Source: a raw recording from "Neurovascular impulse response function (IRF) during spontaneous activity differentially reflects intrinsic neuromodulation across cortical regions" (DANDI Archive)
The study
The authors use widefield imaging of dorsal cortex in awake, head-fixed mice to ask whether the coupling between spontaneous neuronal activity and haemodynamics depends on neuromodulators (norepinephrine, acetylcholine) and arousal.

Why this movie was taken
It is one of many resting-state recordings, with no stimulus, and was not chosen for its content. Female Thy1-jRGECO1a mouse Thy1_207, windows over both hemispheres, anterior up (possibly rotated or mirrored). Left: population neuronal calcium (jRGECO1a). Middle: acetylcholine (GRAB-ACh). Right: total haemoglobin, i.e. blood volume, from reflected light. All show the same field as change from each pixel's clip median; brighter is more. Outside the exposed cortex is black. Single cells are not resolved. The clip runs 0-54 s, 181 frames about 0.3 s apart; in the middle and right panels every other frame is interpolated. Fluorescence was corrected for haemoglobin absorption, but vessel artefacts can remain; motion and bleaching were not corrected for this clip. Display ranges: calcium -5.3 to +15.5% dF/F, GRAB -3.1 to +7.2% dF/F, haemoglobin -2.3 to +3.0 uM. No spatial scale. Separately recorded behaviour (2 s means): body movement is highest at 8-10 s, whisking at 8-12 s, pupil diameter at 10-12 s.

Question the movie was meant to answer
How do spontaneous calcium, acetylcholine and blood-volume signals vary over space and time, and how do they relate to each other and to arousal?

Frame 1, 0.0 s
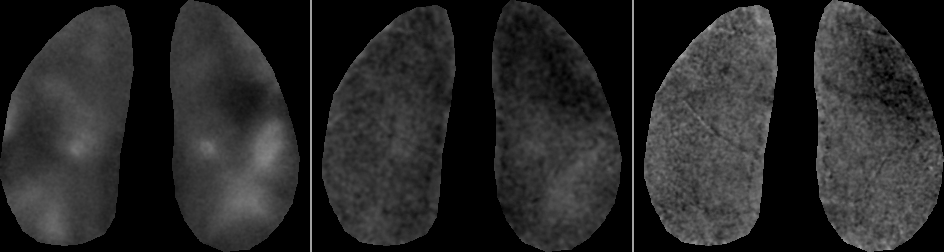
The dorsal cortex of an awake mouse is running without a stimulus, so whatever varies comes from its own circuits, small movements and arousal state. Thy1-driven jRGECO1a reports summed calcium in excitatory neurons, mostly pyramidal cells and their processes. GRAB-ACh reports acetylcholine, which in cortex comes mainly from basal forebrain axons. Total haemoglobin reports blood volume, set largely by arteriole tone. In other work, local activity dilates arterioles about a second later, while noradrenaline released with arousal can constrict them. The experiment asks how far these neuromodulators change that coupling, and the bout of movement, whisking and pupil dilation near 8-12 s should test it.

At the start, activity is patchy and modest. Calcium is raised in small medial foci at matching sites in both hemispheres, as expected of areas linked through the callosum, and in posterior-lateral patches that are stronger in one hemisphere. Acetylcholine is mostly below its clip median, lowest anteriorly in that same hemisphere, which would fit low arousal, although the accelerometer average for 0-2 s is above its recording median, so the animal is not perfectly still. Blood volume is low almost everywhere, about 0.7 uM below its median, and about 1.7 uM below in that hemisphere's anterolateral cortex, overlapping a calcium-poor patch. The overlap suggests lower activity with less dilation, though one frame cannot show lag. Fine lines follow surface vessels, where small movements could mimic volume change.

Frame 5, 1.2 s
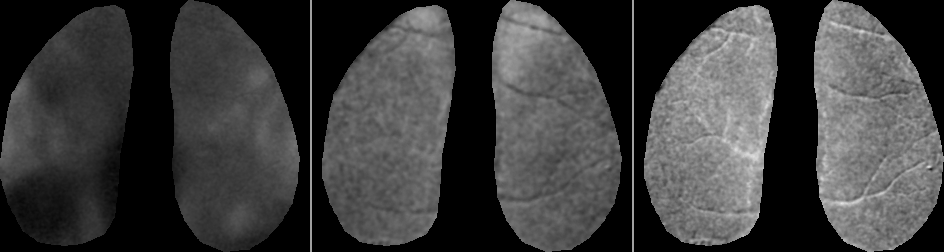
The cortex is running on two timescales. Pyramidal populations regroup within a few hundred milliseconds: posterior cortex falls silent in both hemispheres at 0.6 s, most of the dorsal cortex fires together at 0.9 s, strongest at the medial foci and posteriorly (2-3% dF/F), and by 1.2 s this burst has collapsed, leaving a deep posterior trough in one hemisphere. Such quick swings fit the synchronous membrane-potential fluctuations known from quiet wakefulness, but sampling is too coarse to give their true frequency.

Acetylcholine moves more slowly, from about 1% below its median to about 1% above it within 1.2 s, most in anteromedial frontal cortex of both hemispheres, probably from a small increase in basal forebrain firing. Only three independent acetylcholine and haemoglobin samples span this rise, so its smoothness is not informative. Blood volume also rises broadly, and its anterolateral dip fills in by 1.2 s. The calcium-poor patch there vanished by 0.3 s while the dip lasted past 0.6 s; a lagged vascular response or slower arousal-related control could explain the delay. Surface vessels now stand out, several bright in haemoglobin but dark in GRAB, suggesting vessel filling or movement with incomplete absorption correction, not acetylcholine loss along vessels.

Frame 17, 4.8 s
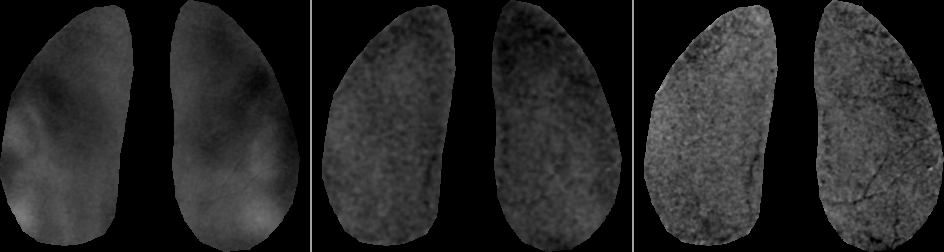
The cortex passes through a brief event involving both hemispheres at 3.0 s, then settles with acetylcholine low. Pyramidal calcium peaks near 3% dF/F in matched medial foci and their surroundings, as acetylcholine rises modestly across mid and posterior cortex. By 4.8 s calcium has regrouped posterolaterally on both sides, while acetylcholine has sunk, lowest anteriorly in one hemisphere. The frontal acetylcholine rise of 1.2 s roughly halves by 1.8 s and is gone by 2.4 s, so it was one swing of a seconds-long fluctuation.

Blood volume slides from 1.2 s and reaches about 1 uM below its median at 3.0 s, with vessels beside the midline emptied most, then largely recovers within 0.6 s. One hemisphere's anterolateral depletion returns as well, so its filling at 1.2 s was short-lived. The gradual fall could include some constriction, but the extra loss along midline vessels and the abrupt recovery fit brief venous emptying or brain movement better. In other mice the large midline veins lose haemoglobin rapidly when locomotion starts (PMC11931294). The accelerometer average is modestly raised at 2-4 s, so a small twitch may have driven the calcium and acetylcholine rises too. The midline vessels also darken in GRAB, so neither signal is trustworthy there, and this dip says little about neurovascular coupling.

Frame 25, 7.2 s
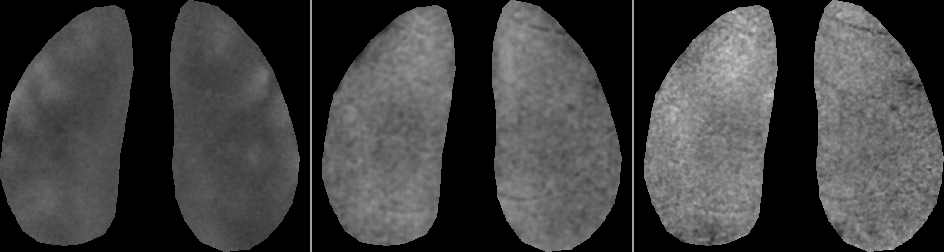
Basal forebrain output to the cortex probably fluctuates upward. Acetylcholine rises from its low at 4.8 s across both hemispheres by 5.4-6.0 s, becoming highest in frontal cortex of one of them, ebbs at 6.6 s, and is raised across both by 7.2 s, most frontally. Body movement is at its lowest from 4 to 8 s, while the pupil average starts to widen in the 6-8 s bin, so arousal may be building before the animal moves, though 2 s averages cannot fix either onset.

Pyramidal populations remain in fast, regional alternation. Calcium troughs deepen at matched mid-anterior sites at 4.8-5.1 s, then a posterior trough, stronger in one hemisphere, appears at 5.7 s and is largely gone by 6.0 s. Such brief silences fit synchronized down states of quiet wakefulness. Frontal and lateral populations fire at 6.6 s, mostly in one hemisphere. By 7.2 s activity is more even and slightly raised nearly everywhere, with matched anterolateral patches.

Blood volume rises and stays high from 6.0 s in the frontal region where acetylcholine was highest. Calcium was modestly raised there at 5.1 s and again from 6.0 s, so lagged dilation is possible, but cholinergic dilation or incomplete haemoglobin correction could also link the signals. Vessels darken in both GRAB and haemoglobin at 5.7-6.0 s, probably from slight brain movement.

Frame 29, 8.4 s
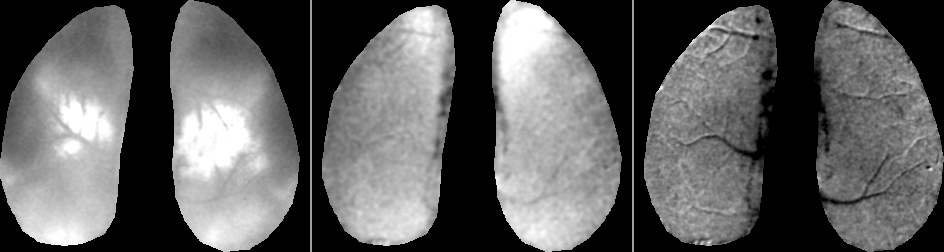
The cortex switches abruptly into what is probably an arousal and movement response. Pyramidal calcium stays low until 7.8 s, appears at matched medial mid-cortical foci in both hemispheres by 8.1 s, and exceeds the display range there at 8.4 s. Posterior cortex rises almost as strongly, and frontal and lateral cortex rise at the same moments but much less. The foci probably include limb and trunk sensorimotor cortex, driven by movement commands, sensory feedback or both. Vessel outlines shift by 7.5 s, suggesting that the brain, and perhaps the body, moved before the surge.

Acetylcholine jumps across both hemispheres between 7.8 and 8.4 s, most in frontomedial cortex where calcium is weaker, so basal forebrain release is not simply tracking local firing. Its samples are 0.6 s apart, which prevents ordering it against calcium. The rise seen at 7.2 s had eased by 7.8 s but remained about 1.5% above median frontally, so it may be an early stage of the same arousal. In other mice, cholinergic axons across dorsal cortex share a signal that follows pupil and whisking (PMC10238096).

Blood volume shows no matching increase yet, as expected from lagged dilation. The vessels beside the midline darken sharply, as large midline veins do at locomotion onset in other mice (PMC11931294), although displacement could add to it.

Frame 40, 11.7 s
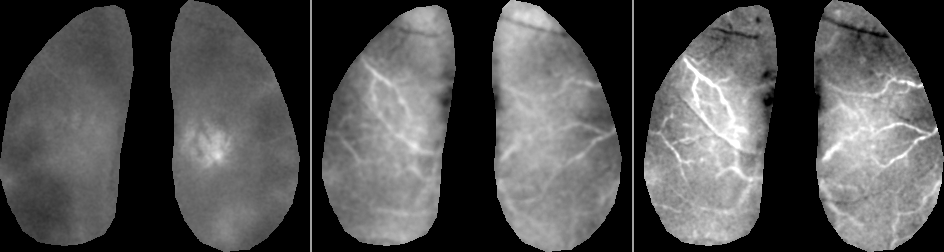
The arousal response has now reached the cortical blood vessels. Arterioles probably dilate from about 9.0 s, within a second of the first calcium surge: branching vessels and tissue fill strongly by 9.6 s, around the medial foci and posteriorly. These persistently bright trees are probably arteries, and the darker vessels draining to the midline probably veins.

Pyramidal cells at the medial foci partly quieten by 9.3 s, surge again from 9.9 to 10.5 s, and weaken to a few per cent by 11.7 s, when one hemisphere's focus dominates. Two activity bouts fit continued movement, then its end.

Acetylcholine outlasts the first surge and is highest at 9.6-10.2 s, then drops by 10.8 s and recovers slightly at 11.4 s. Its bright vessel trees match haemoglobin, so they are probably correction residue.

Frontal blood volume falls below its median from 10.2 s, to about 1.2 uM below at 10.8 s, despite high acetylcholine there, while mid-cortex around the foci stays filled. Acetylcholine alone therefore does not set dilation. Weak frontal firing plus noradrenergic constriction, timed with pupil dilation, is plausible, but noradrenaline is not measured here.

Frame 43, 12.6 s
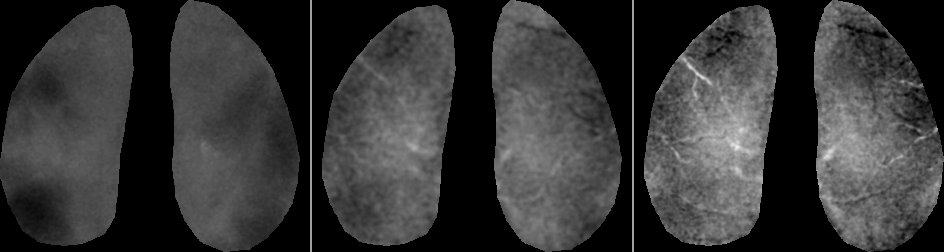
The cortex is coming out of the arousal response, and its vessels follow its neurons. Pyramidal cells at the medial foci fade by 12.0 s and are close to their median by 12.3 s. Calcium troughs then deepen, most in posterolateral cortex of one hemisphere and at anterolateral sites in both, probably as synchronized, quiet-state fluctuations return.

Acetylcholine falls across both hemispheres. Frontal cortex, where it had been highest, drops furthest and is near its median by 12.6 s, while mid-cortex is still slightly raised, so the frontomedial bias of release is lost as basal forebrain output probably subsides.

Blood volume peaks for a second time around the medial foci at 12.0 s, about 1.5 s after the second calcium surge there, consistent with lagged dilation, and the depleted frontal cortex briefly refills to slightly above its median. By 12.6 s frontal and lateral cortex are depleted again and arterial branches have faded, while parts of their trunks and the tissue near the foci remain filled. Lost neuronal drive could explain this, but the drop is rapid and widespread, so noradrenergic constriction, pressure change or residual movement may contribute.

The dark midline patches and one vessel's paired bright and dark edges vanish by 12.0 s, so displacement contributed to the vessel contrast at 11.7 s.

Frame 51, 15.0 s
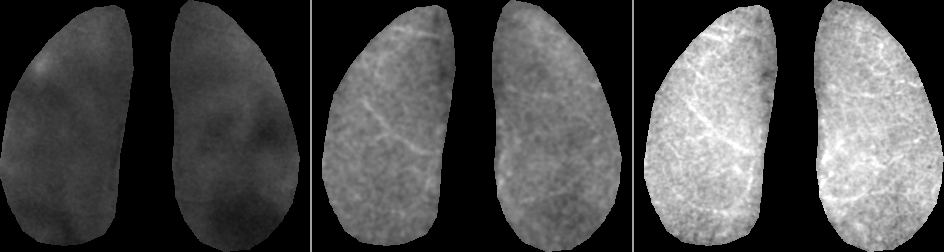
The cortical vessels empty, then refill almost everywhere, with only a loose link to local firing. Blood volume falls below its median in every region by 13.2 s, most anteriorly and laterally, and is recovering by 13.8 s. It is high in both hemispheres by 14.4-15.0 s, including frontal areas depleted for most of the time since 10.2 s.

Pyramidal cells stay mostly quiet, with a small posterior rise by 13.8 s. At 14.1 s they fire in a brief, bilateral burst across mid and posterior cortex, 3-4% dF/F, that is gone by 14.7 s, probably a synchronized quiet-state event. The burst may add lagged dilation, but refilling has already begun and includes weakly active frontal cortex. A widespread influence is therefore likely, perhaps noradrenergic constriction wearing off after pupil dilation, or a systemic pressure change; neither is measured. Large haemodynamic fluctuations shared across cortex and correlated with the pupil are known in other awake mice (PMC4922613).

GRAB-ACh dims to about 13.8 s, when vessels darken far more than tissue, some without matching haemoglobin loss. Imperfect absorption correction, perhaps from changing oxygenation, makes this dip weak evidence for acetylcholine. Frontal tissue then brightens by 14.4 s, more in one hemisphere, while vessels are still dark, so a small frontal release with or after the burst is more credible.

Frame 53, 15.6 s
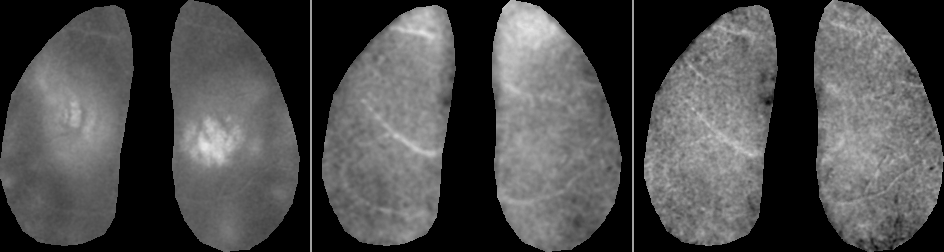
The cortex abruptly leaves its quiet state again. Pyramidal populations at the medial sensorimotor foci fire together in both hemispheres by 15.3 s, reaching 8-9% dF/F, while surrounding and posterior cortex also rise. By 15.6 s the foci are weaker but still active; dark streaks across them are probably overlying vessels. The event resembles the 8.4 s surge at smaller size, and the separately recorded movement and whisking averages rise at 14-16 s while the pupil does not widen again, so a short movement with little added arousal is likely.

Acetylcholine is raised by 15.6 s, most in frontal tissue of both hemispheres, where calcium stays weaker. This again suggests basal forebrain release that does not mirror local firing. Falling haemoglobin could brighten GRAB if undercorrected, but its fall is far broader than this frontal rise.

Blood volume drops almost everywhere, by more than 1 uM within 0.6 s, too soon and too widely to be a response to these foci. Pressure change, venous emptying or displacement is likelier. This rapid reversal weakens my suggestion that the refilling at 15.0 s reflected noradrenergic constriction wearing off.

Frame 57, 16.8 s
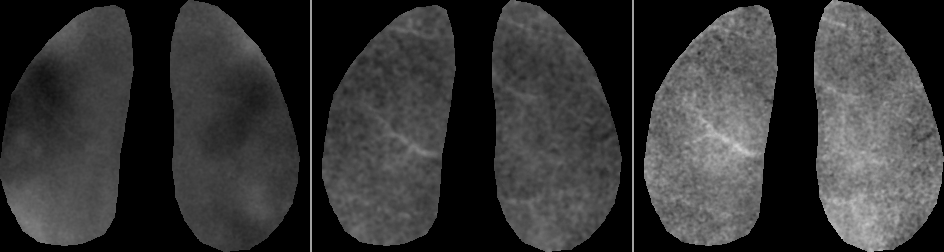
The cortex drops back into its quiet state within about a second, ending a much shorter activation than the one at 8-12 s. Pyramidal cells at both medial foci decline together, to about half by 15.9 s and near their median by 16.5 s, a little later in one hemisphere. Small posterior and posterolateral patches stay active until 16.5 s, before matched anterolateral troughs deepen by 16.8 s, probably synchronized silence shared through callosal or thalamic pathways.

Acetylcholine declines with the event: its frontal patches fade by 16.2 s and both hemispheres are near median by 16.8 s, so basal forebrain release was probably a brief pulse. Rising haemoglobin could dim an undercorrected GRAB signal, but frontal GRAB falls most where blood volume rises least.

Blood volume rebounds partly by 16.2 s, most in anterolateral and lateral cortex. It remains highest around the former foci, and by 16.8 s, when other regions are back near median, about 0.5 uM of extra filling persists there, about 1.5 s after they fired. This fits local lagged dilation superimposed on a widespread rebound, although mid-cortex was already fuller than average at 15.0 s. Frontal cortex stays less filled despite its acetylcholine pulse, again favouring local firing over acetylcholine as the dilating signal.

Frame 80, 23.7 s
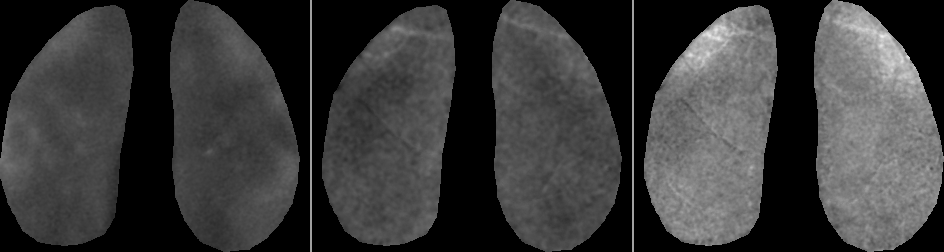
The cortex stays in quiet-state alternation, with brief shared bursts and a forward shift that frontal vessels follow. Pyramidal cells at the medial foci fire together in both hemispheres at 17.1, 18.3, 19.5, 21.0 and 23.4 s, 2-4% dF/F each time, and each burst is gone within 0.3-0.6 s. Between bursts, matched frontal and lateral patches fire at 19.2 s, broader frontal cortex at 20.4 s, and anterolateral patches at 21.9-22.5 s, while lateral cortex of one hemisphere swings between deep silence and strong firing.

Frontal and anterolateral blood volume is raised by 21.6 s, most in one hemisphere, and is still high at 23.7 s, when calcium has faded, while the mid-cortical filling left by the earlier foci evens out. Repeated local firing with slow, lagged dilation fits best, and supports weak firing as one reason these vessels stayed depleted earlier.

Acetylcholine rises about 1% at 21.0 s together with the strongest burst and is gone by 21.6 s. Midline vessels empty sharply in the same sample, so a twitch, venous emptying or undercorrection could contribute. Movement and whisking averages are raised at 18-20 s but not clearly afterwards. At 22.2-22.5 s GRAB-ACh stays higher over the firing anterolateral patches, then weakens while blood volume stays high, so haemoglobin residue alone is unlikely; local release or calcium-signal crosstalk could contribute.

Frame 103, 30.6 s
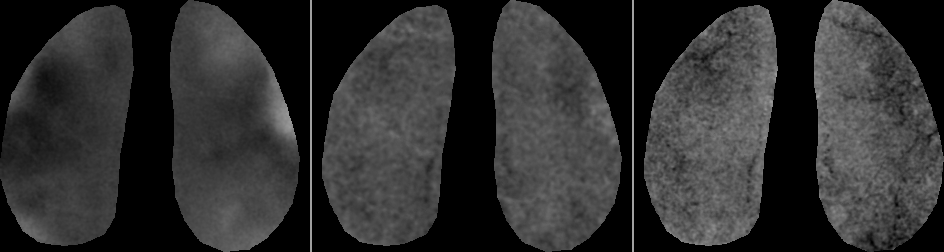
The cortex shows neurovascular coupling in both directions here, on top of widespread vascular swings. Anterolateral populations fall silent repeatedly from 24.0 s, with short recoveries, most deeply at 26.1-28.2 s at matched sites. Blood volume dips broadly at 25.2 s and refills by 25.8 s, frontal cortex included, but at 27.0-27.6 s anterolateral cortex sinks about 1 uM below its median while other regions stay near theirs, probably because its arterioles lost neuronal drive. A lateral focus in one hemisphere fires at 27.0 s, about 6% dF/F, followed by higher nearby blood volume at 27.6-28.2 s.

The medial foci burst at 25.2 s while acetylcholine is low, so firing does not always bring release. They fire again at 27.9-28.2 and 28.8 s, and at 28.8 s acetylcholine rises frontomedially by 2-3%, resembling the 15.6 s event. Movement and whisking averages are also raised at 28-30 s, so a small movement or arousal is likely, though the pupil hardly changes. GRAB stays low anterolaterally, where haemoglobin is also low, so undercorrection does not easily explain its pattern.

Blood volume surges by 29.4 s and falls by 30.6 s. Lagged dilation may contribute, but the surge includes weakly active cortex and midline vessels, suggesting pressure or venous change. At 30.6 s a lateral focus fires strongly in one hemisphere without local filling yet.

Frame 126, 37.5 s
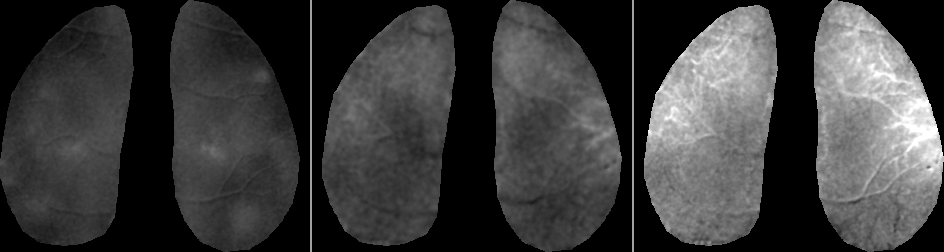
The lateral cortex now gives the clearest local neurovascular coupling so far. Pyramidal cells fire laterally in one hemisphere at 30.6 s, then, after a deep mid-cortical silence near 31 s, at matched lateral sites in both and in frontal cortex through 31.8-33.0 s. Frontal and lateral blood volume turns from low to high by 33.0 s. Lateral populations fire together again at 36.3-36.9 s, up to 8% dF/F, while blood volume there is still modest. By 37.5 s they are quiet, but branching, probably arterial trees have filled strongly around those sites, most in one hemisphere. The lag of about a second and the regional match fit local dilation, possibly conducted upstream along the arteries; frontal filling also follows milder firing.

The medial foci burst at 33.6, 36.0 and 37.2 s, leaving only faint traces at 37.5 s. Acetylcholine rises frontally by 3-4% at 33.6 s, before the broad filling of 34.2 s and while frontal blood volume is below its 33.0 s level, so release is likely. At 36.0 s the foci fire as strongly or more so, 3-5%, yet acetylcholine is below its median, so the two can separate. The filling at 34.2 s is broad and nearly gone by 34.8 s, so pressure or movement probably contributes. The lateral GRAB trees at 37.5 s copy haemoglobin and are no evidence of release.

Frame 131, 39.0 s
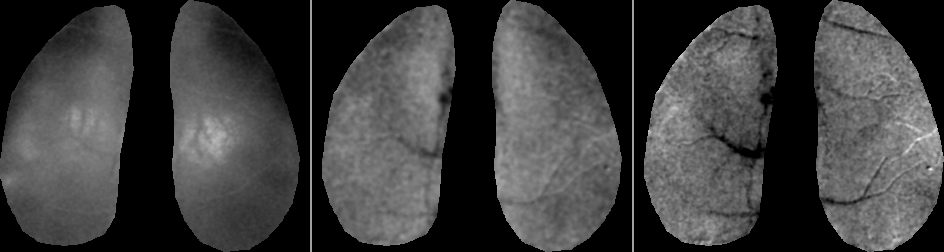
The cortex passes from widespread silence into another bilateral burst of the medial foci. Pyramidal cells at the faint medial foci fall quiet by 37.8 s. Silence then spreads from posterior to matched anterolateral and mid-cortical sites, while lateral populations fire by 38.7 s, mainly in one hemisphere. Within 0.3 s the mid-cortical silence ends and the medial foci fire in both hemispheres, about 4-5% dF/F, with the brightest core in one; frontal tips stay quiet. A small arousal is possible, but movement and whisking averages are barely raised and the pupil is flat, so this burst is closer to those of the preceding quiet period than to the 8.4 s response.

Acetylcholine rises broadly by 39.0 s, most frontomedially. Because GRAB vessels brighten and darken with haemoglobin here, correction residue should dim tissue as blood volume falls, so release is likely.

The large vessel reaching the midline in one hemisphere, probably a vein, fills at 37.8-38.1 s, possibly downstream of the lateral dilation, then empties sharply as tissue filling recedes. Venous pressure change, displacement or both fit better than a response to the new foci. Lateral arterial branches in the other hemisphere remain filled, so that local dilation outlasts its drive.

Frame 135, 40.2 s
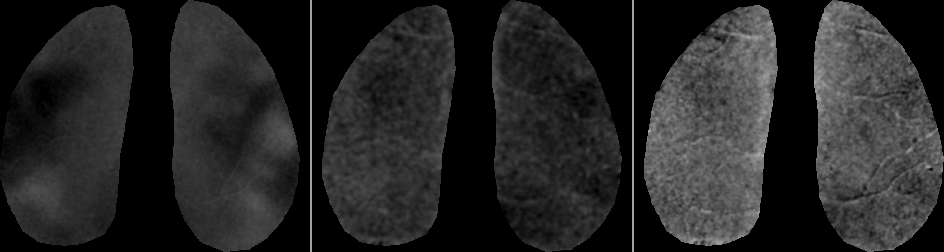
The cortex ends this activation within 0.3 s and returns to quiet-state alternation. Pyramidal cells at both medial foci are quiet by 39.3 s. A deep posterior silence appears in one hemisphere at 39.6 s and is gone by 39.9 s; by 40.2 s anterolateral populations are silent on both sides while posterolateral patches fire, again suggesting callosal or thalamic coordination.

Acetylcholine falls across both hemispheres, lowest anteriorly in one, so basal forebrain release was probably another short pulse. Up to 39.6 s it falls as blood volume rises, opposite to the residue on vessels, so a real decline is likely.

The emptied midline vein refills by 39.6 s, again favouring venous pressure change or displacement over arteriole tone. Lateral arterial filling fades by 40.2 s, but paired bright and dark vessel edges then suggest slight displacement. Unlike at 16.2 s, no distinct filling surrounds the former foci about a second after firing; perhaps this burst was too brief.

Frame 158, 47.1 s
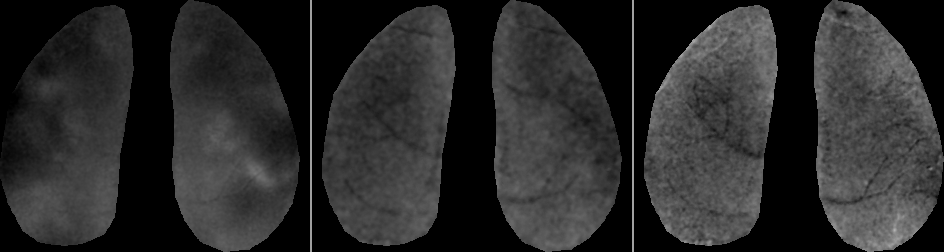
The cortex keeps producing brief medial bursts, recruiting acetylcholine only sometimes, and then falls into a deep, widespread silence. Pyramidal cells at the medial foci fire at 41.1 s, more strongly in one hemisphere, at 42.9 s, and more weakly at 44.4 s. Acetylcholine is only slightly raised along frontomedial cortex at 41.4 s and is low by 43.8 s. It rises about 2% frontomedially at 44.4 s, when the foci fire weakly and blood volume is near its median, so blood-volume residue is an unlikely cause; it is over by 45.6 s. Movement averages do not stand out and the pupil is near its smallest, so an arousal link is unproven.

Anterolateral populations then fire strongly in both hemispheres at 45.6 s beside lateral and posterolateral silence, and posterolateral ones at 46.5 s. At 46.8 s mid and anterior cortex go silent on both sides, the lowest mean calcium so far. By 47.1 s an oblique posterolateral band fires in one hemisphere only, so local circuits can act without their partners.

No distinct filling marks the former foci. Blood volume drops across both hemispheres by 45.6 s, before the deep silence, so that silence did not cause it. In one hemisphere's mid-cortex a branching tree darkens by 46.8 s. It includes arterial branches that filled at 11.7 s as well as the vein to the midline, so mild arteriole constriction is plausible alongside venous emptying.

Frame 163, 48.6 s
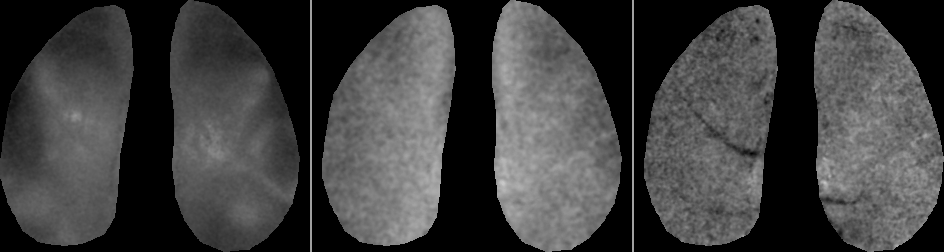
The cortex activates twice, about 1.2 s apart, with a widespread low between. By 47.4 s pyramidal cells fire at both medial foci, more strongly in the hemisphere where the oblique band was already active. The band extends laterally while a small patch fires at the other hemisphere's lateral edge, so the one-sidedness at 47.1 s was at least partly a difference in timing or strength. Calcium collapses by 47.7 s, leaving a deep posterior silence beside the band, then returns more weakly at the foci by 48.6 s. Movement is modestly raised in the 48-50 s average but not at 46-48 s, so a twitch may accompany the second burst; the first has no clear behavioural mark.

Acetylcholine rises first frontomedially, sinks by 48.0 s, then rises more broadly and higher by 48.6 s, about 2%, though calcium is weaker. Haemoglobin in tissue changes little between these samples, so undercorrection alone is unlikely to make both pulses.

Paired bright and dark vessel edges at 48.0 s show displacement. Tissue blood volume recovers by 48.0 s and then stays nearly flat, while the midline vein darkens again at 48.6 s. Filling is slightly higher around the stronger focus and band, perhaps a small lagged dilation.

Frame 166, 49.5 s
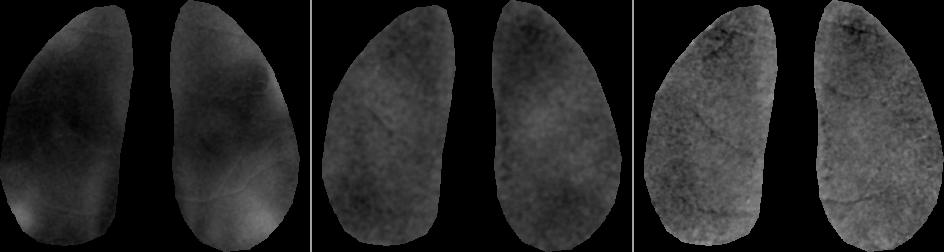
The cortex ends its second brief activation and returns to quiet-state alternation. Pyramidal cells at the medial foci weaken by 48.9 s as lateral-edge populations fire on both sides and posterior cortex falls silent. The foci linger faintly at 49.2 s. By 49.5 s mid-cortex is deeply silent in both hemispheres while posterolateral populations, silent moments before, fire bilaterally with anterolateral patches. This near-reversal again suggests callosal or thalamic coordination.

Acetylcholine falls steadily across both hemispheres, lowest anteriorly in one, probably as basal forebrain release subsides. Recovering haemoglobin could exaggerate the early fall, but GRAB keeps dimming at 49.5 s as blood volume eases, so some decline is probably real. GRAB also stays low posterolaterally when calcium rises there, arguing against simple calcium crosstalk, although interpolation limits timing.

Blood volume rebounds broadly by 49.2 s and the emptied midline vein refills, favouring venous or pressure change over focal dilation. Frontal tips stay depleted, consistent with their weak earlier firing.

